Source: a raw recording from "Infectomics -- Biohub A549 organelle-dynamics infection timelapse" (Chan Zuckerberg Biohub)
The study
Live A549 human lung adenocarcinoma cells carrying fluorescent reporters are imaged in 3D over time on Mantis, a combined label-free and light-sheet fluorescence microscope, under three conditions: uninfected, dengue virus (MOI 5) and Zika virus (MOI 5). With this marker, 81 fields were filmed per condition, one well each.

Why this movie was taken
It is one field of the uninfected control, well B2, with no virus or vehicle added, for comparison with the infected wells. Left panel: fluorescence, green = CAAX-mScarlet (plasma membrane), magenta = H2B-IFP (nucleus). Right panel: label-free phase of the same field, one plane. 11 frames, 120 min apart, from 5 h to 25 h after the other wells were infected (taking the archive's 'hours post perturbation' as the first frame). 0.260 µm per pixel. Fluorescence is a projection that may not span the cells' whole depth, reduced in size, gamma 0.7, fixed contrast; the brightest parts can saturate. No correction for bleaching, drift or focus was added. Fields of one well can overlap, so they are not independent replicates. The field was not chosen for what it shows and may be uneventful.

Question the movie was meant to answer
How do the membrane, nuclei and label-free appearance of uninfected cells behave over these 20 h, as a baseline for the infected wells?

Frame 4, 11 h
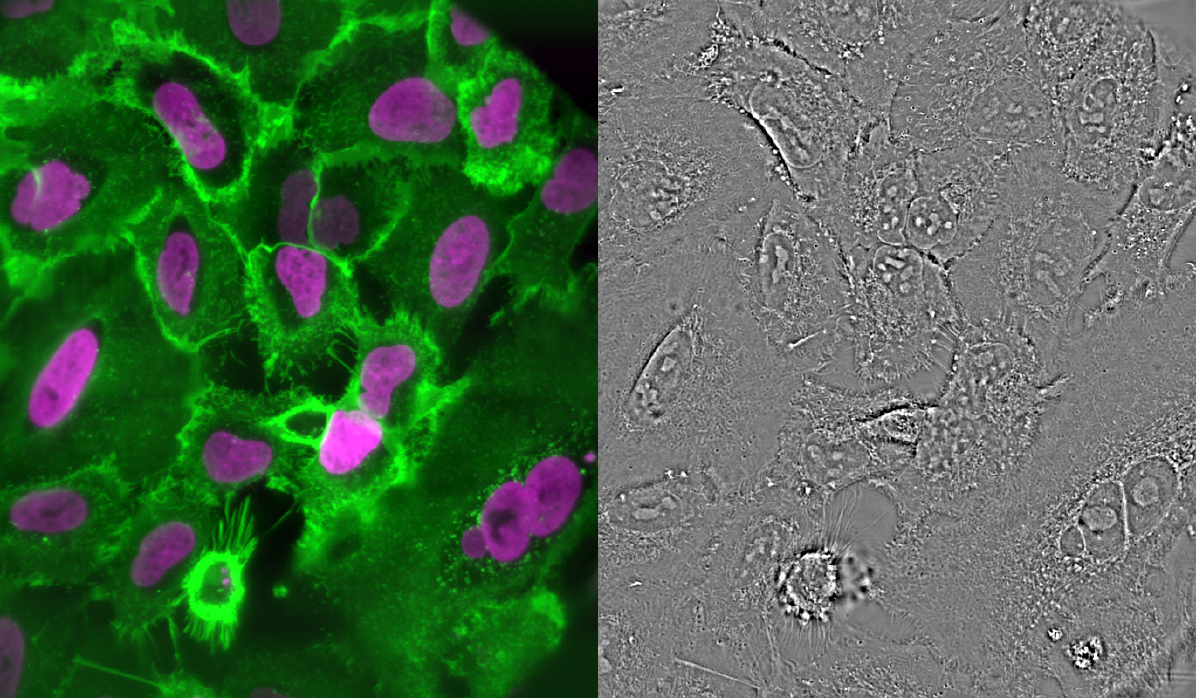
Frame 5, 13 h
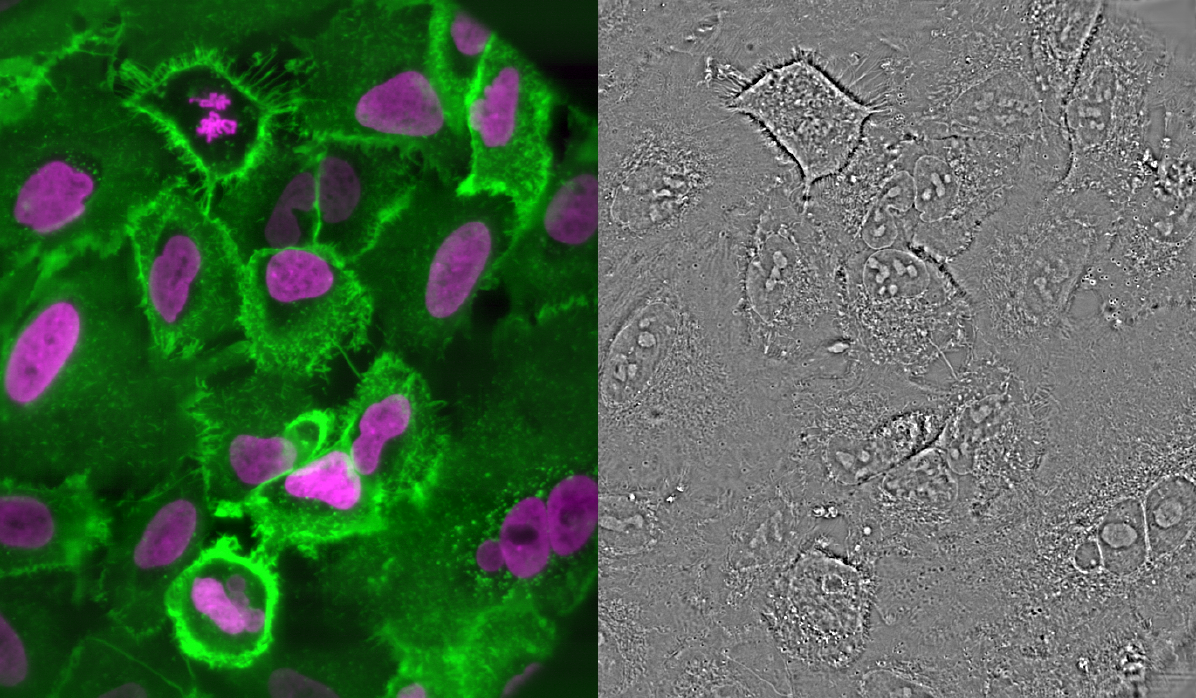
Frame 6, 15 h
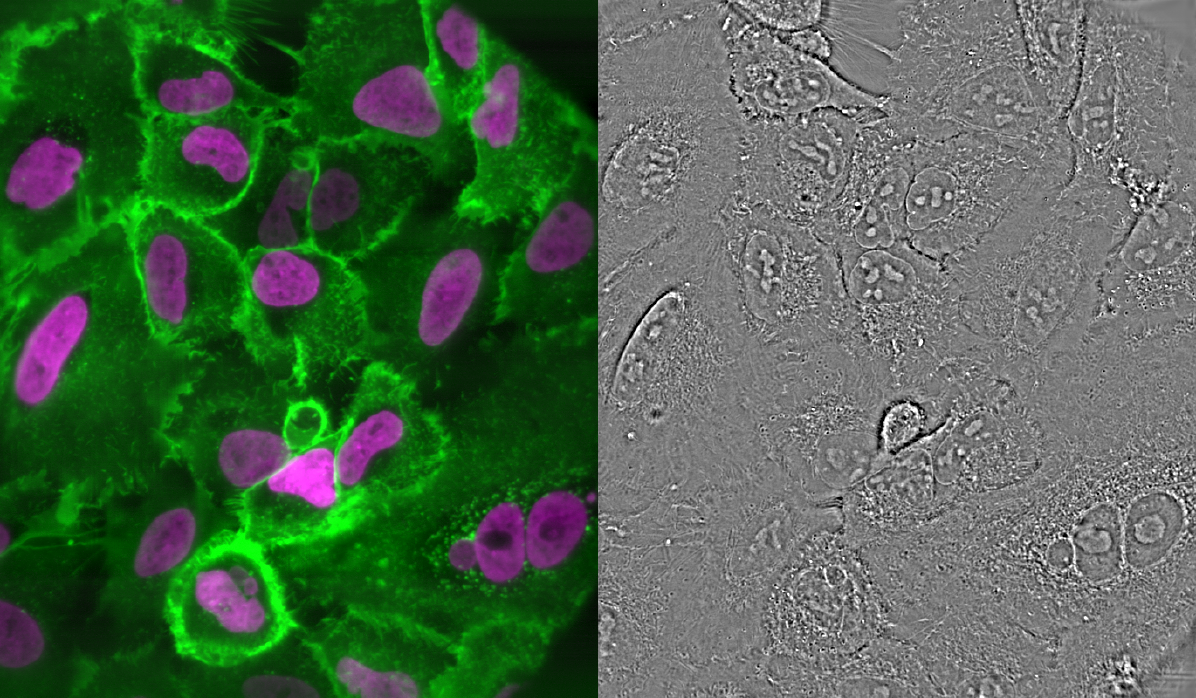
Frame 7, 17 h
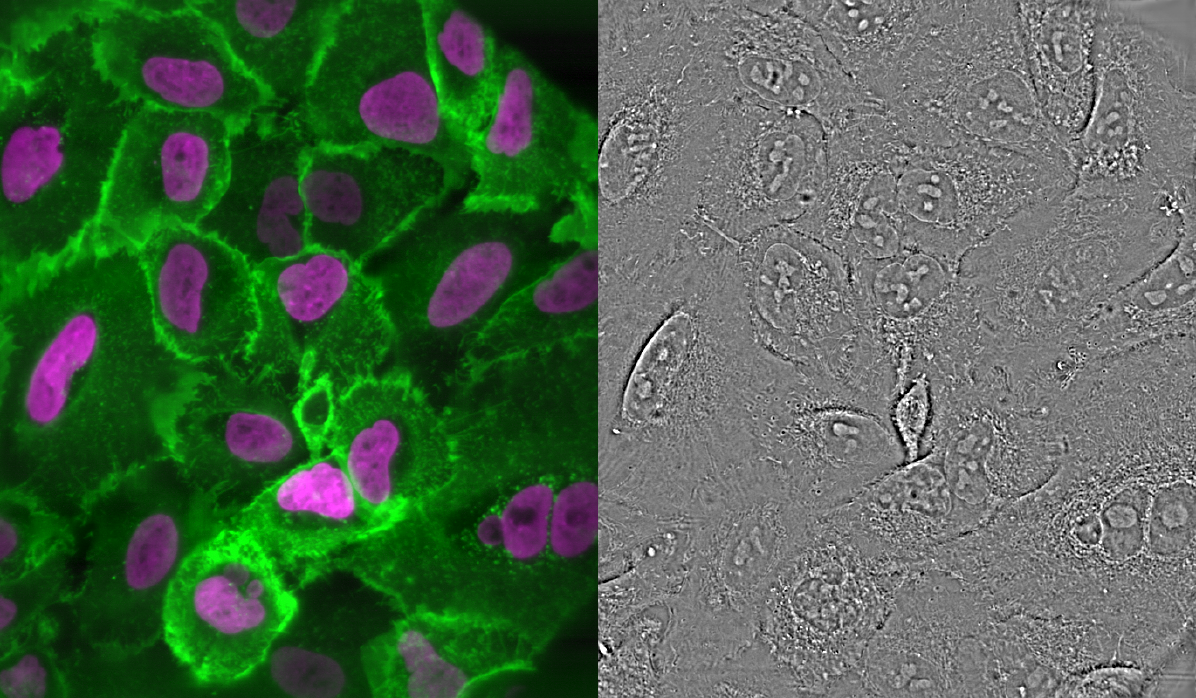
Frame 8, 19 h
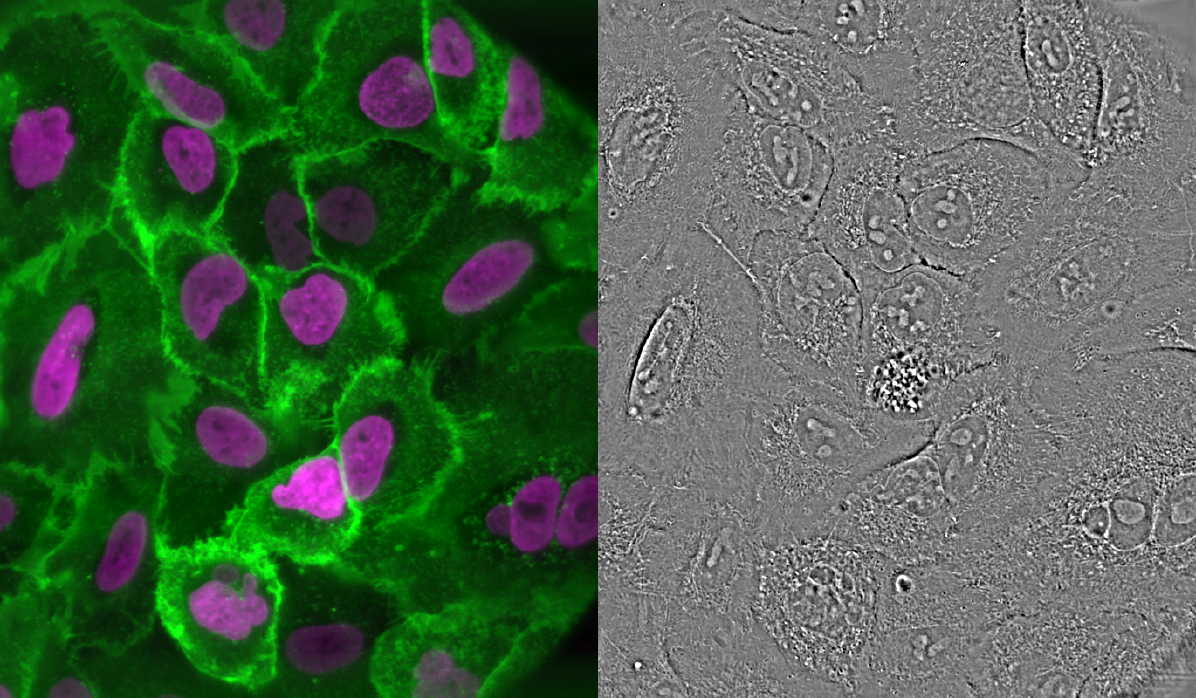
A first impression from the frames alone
After rounding, one nucleus progressively becomes a cluster of rounded, dim micronucleus-like bodies. Frames: at 13 h the respread cell has one lobed nucleus with one or two dim small lobes. By 19 to 25 h several rounded dimmer bodies sit at the same side of the nucleus, phase shows a matching rosette of round compartments, and CAAX overlies the cluster at 23 h. So the defect does not merely persist; it appears to develop through interphase. Known: micronuclei can swell, rupture or be invaded by ER. Inference: lagging chromosomes after slippage or failed cytokinesis formed micronuclei that swelled or were pulled apart later. Budding from a weakened main nucleus, or vacuoles indenting it, would look similar.

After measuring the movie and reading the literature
Side nuclei appear with rounding, then persist
One uninfected lung cancer cell rounded up and was next seen, spread again, with a large nucleus, two dimmer side bodies and a lobe; these were all present in that first frame and the same parts were still there 12 hours later, so they did not build up gradually.

In one cell of this uninfected field, a smooth oval nucleus at 5-9 h is followed by a small rounded cell at 11 h and a spread cell at 13 h. At 13 h it already carries the parts seen later: a large nucleus, a very dim round body A, a medium one B, and an attached lobe C. A and B are present in 7 of 7 frames from then on. The first reader's rounded dim bodies and phase rings are real. The claim that the cluster develops through interphase is not supported: no body is added, and the cluster's H2B total stays within 1263-1449 units. Rotation and flattening of the nucleus make the parts easier to see late on.

A's width goes from about 5.3 to 7 µm by 17 h and then holds, while the whole cluster also grows in area. Three results weaken a swelling special to A: one frame between is hidden, its density relative to the main nucleus is flat, and its summed H2B rises rather than staying constant. The projection, whose depth is unknown and which lost most of the chromatin at 11 h, could produce part or all of the size change.

A and B contain H2B, so they are not vacuoles. A is dark in CAAX like a nucleus; the 23 h CAAX patch lies over the main nucleus instead. No dark gap separates A from the nucleus, so a bleb is possible; low H2B density is a published mark of blebs.

Mitosis is inferred. I noticed no comparably bright sister, but H2B does not settle whether the cell divided: 0.87 from 9 to 13 h, yet 0.57 from 7 to 13 h.

A detector that finds A in all seven frames found no persistent counterpart in 5 other movies, with two hits uninspected. In this movie it also fired repeatedly beside the multi-nucleated cell at the right, not inspected, so A is not shown to be unique. Lobed nuclei and bright buds are common.

The record has no paper. The phenomenon is known: in HeLa H2B-GFP cells most micronuclei appear directly after mitosis and persist, and those from lagging chromatids are relaxed and H2B-dim (PMC2851613). This is best read as an ordinary example in one control cell. The 3D stack with lamin and NLS reporters would decide between micronucleus and bleb.

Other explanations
(1) View change (rotation, flattening, depth cut-off). For: the nucleus turns and flattens; the projection demonstrably loses chromatin at 11 h; A's summed H2B rises. Against: A's width is higher in most later frames with a free edge. About 0.9 that it helps make the cluster look more developed; about 0.35 that it accounts for A's size change.
(2) A is a bleb/herniation of the re-formed nucleus. For: H2B density is low as in blebs (bleb:body 0.58 in PMC13060922); A touches the nucleus throughout; no dark gap between them in frames 7-11, the frames profiled. Against: A is dimmer (about 0.23), already about 5 µm at 13 h. About 0.2.
(3) Budding or fragmentation during interphase, the first reader's alternative. No new body after 13 h; budding before 13 h is not resolved. About 0.07.
(4) Vacuoles: A and B contain H2B; under 0.03.
(5) Ruptured micronucleus: dark in CAAX like a nucleus, but no rupture reporter; cannot tell.
(6) Illumination or reporter effects on mitosis: not testable.

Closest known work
Nearest, PMC2851613 (opened): HeLa H2B-GFP time-lapse. Most micronuclei appear directly after mitosis and are kept for up to one cell cycle; those from lagging chromatids have relaxed, H2B-dim chromatin, bridge-derived ones condensed. Same: appearance with mitosis, persistence, a dim round body. Differs: HeLa and hydroxyurea, 10-20 min frames. Left as new: only the early width change of A, n = 1 and not secure.
PMC7502055 (opened): most micronuclei persist unaltered; etoposide, HeLa.
PMC13060922 and PMC11883270 (opened): blebs have lowered H2B/DNA density; how to tell blebs from micronuclei; other cell lines.
PMC8605325 (opened): micronucleus size, lamin and stability; RPE-1, reversine.
PMC8080619 (opened): review of rupture; no swelling in the passages returned.
PMC3206950 (not opened, abstract): micronuclei from interphase budding.

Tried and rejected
Watershed split of the cluster leaked; only totals used, and A's share quoted only as evidence against. Circle fits wrong for A in frames 6, 7, 9 and B in frame 6; chords used, themselves sparse in frames 6 and 10. Frame 11 ellipse for A off-centre, giving a ratio of 0.16; corrected core 0.091-0.093, about 0.22 of main. Control bud in other5: density ratio 1.34-1.40 in frames 5 and 7, 1.24 in frame 11; frames 3, 8, 9 mis-centred or failed and discarded. A dark gap proving A separate was sought and not found. H2B totals as a test of undivided exit: inconclusive, depends on whether 7 h or 9 h is the baseline. Frame 1 totals not used (saturation). Linking the 11 h spots to A and B: not possible with one frame.

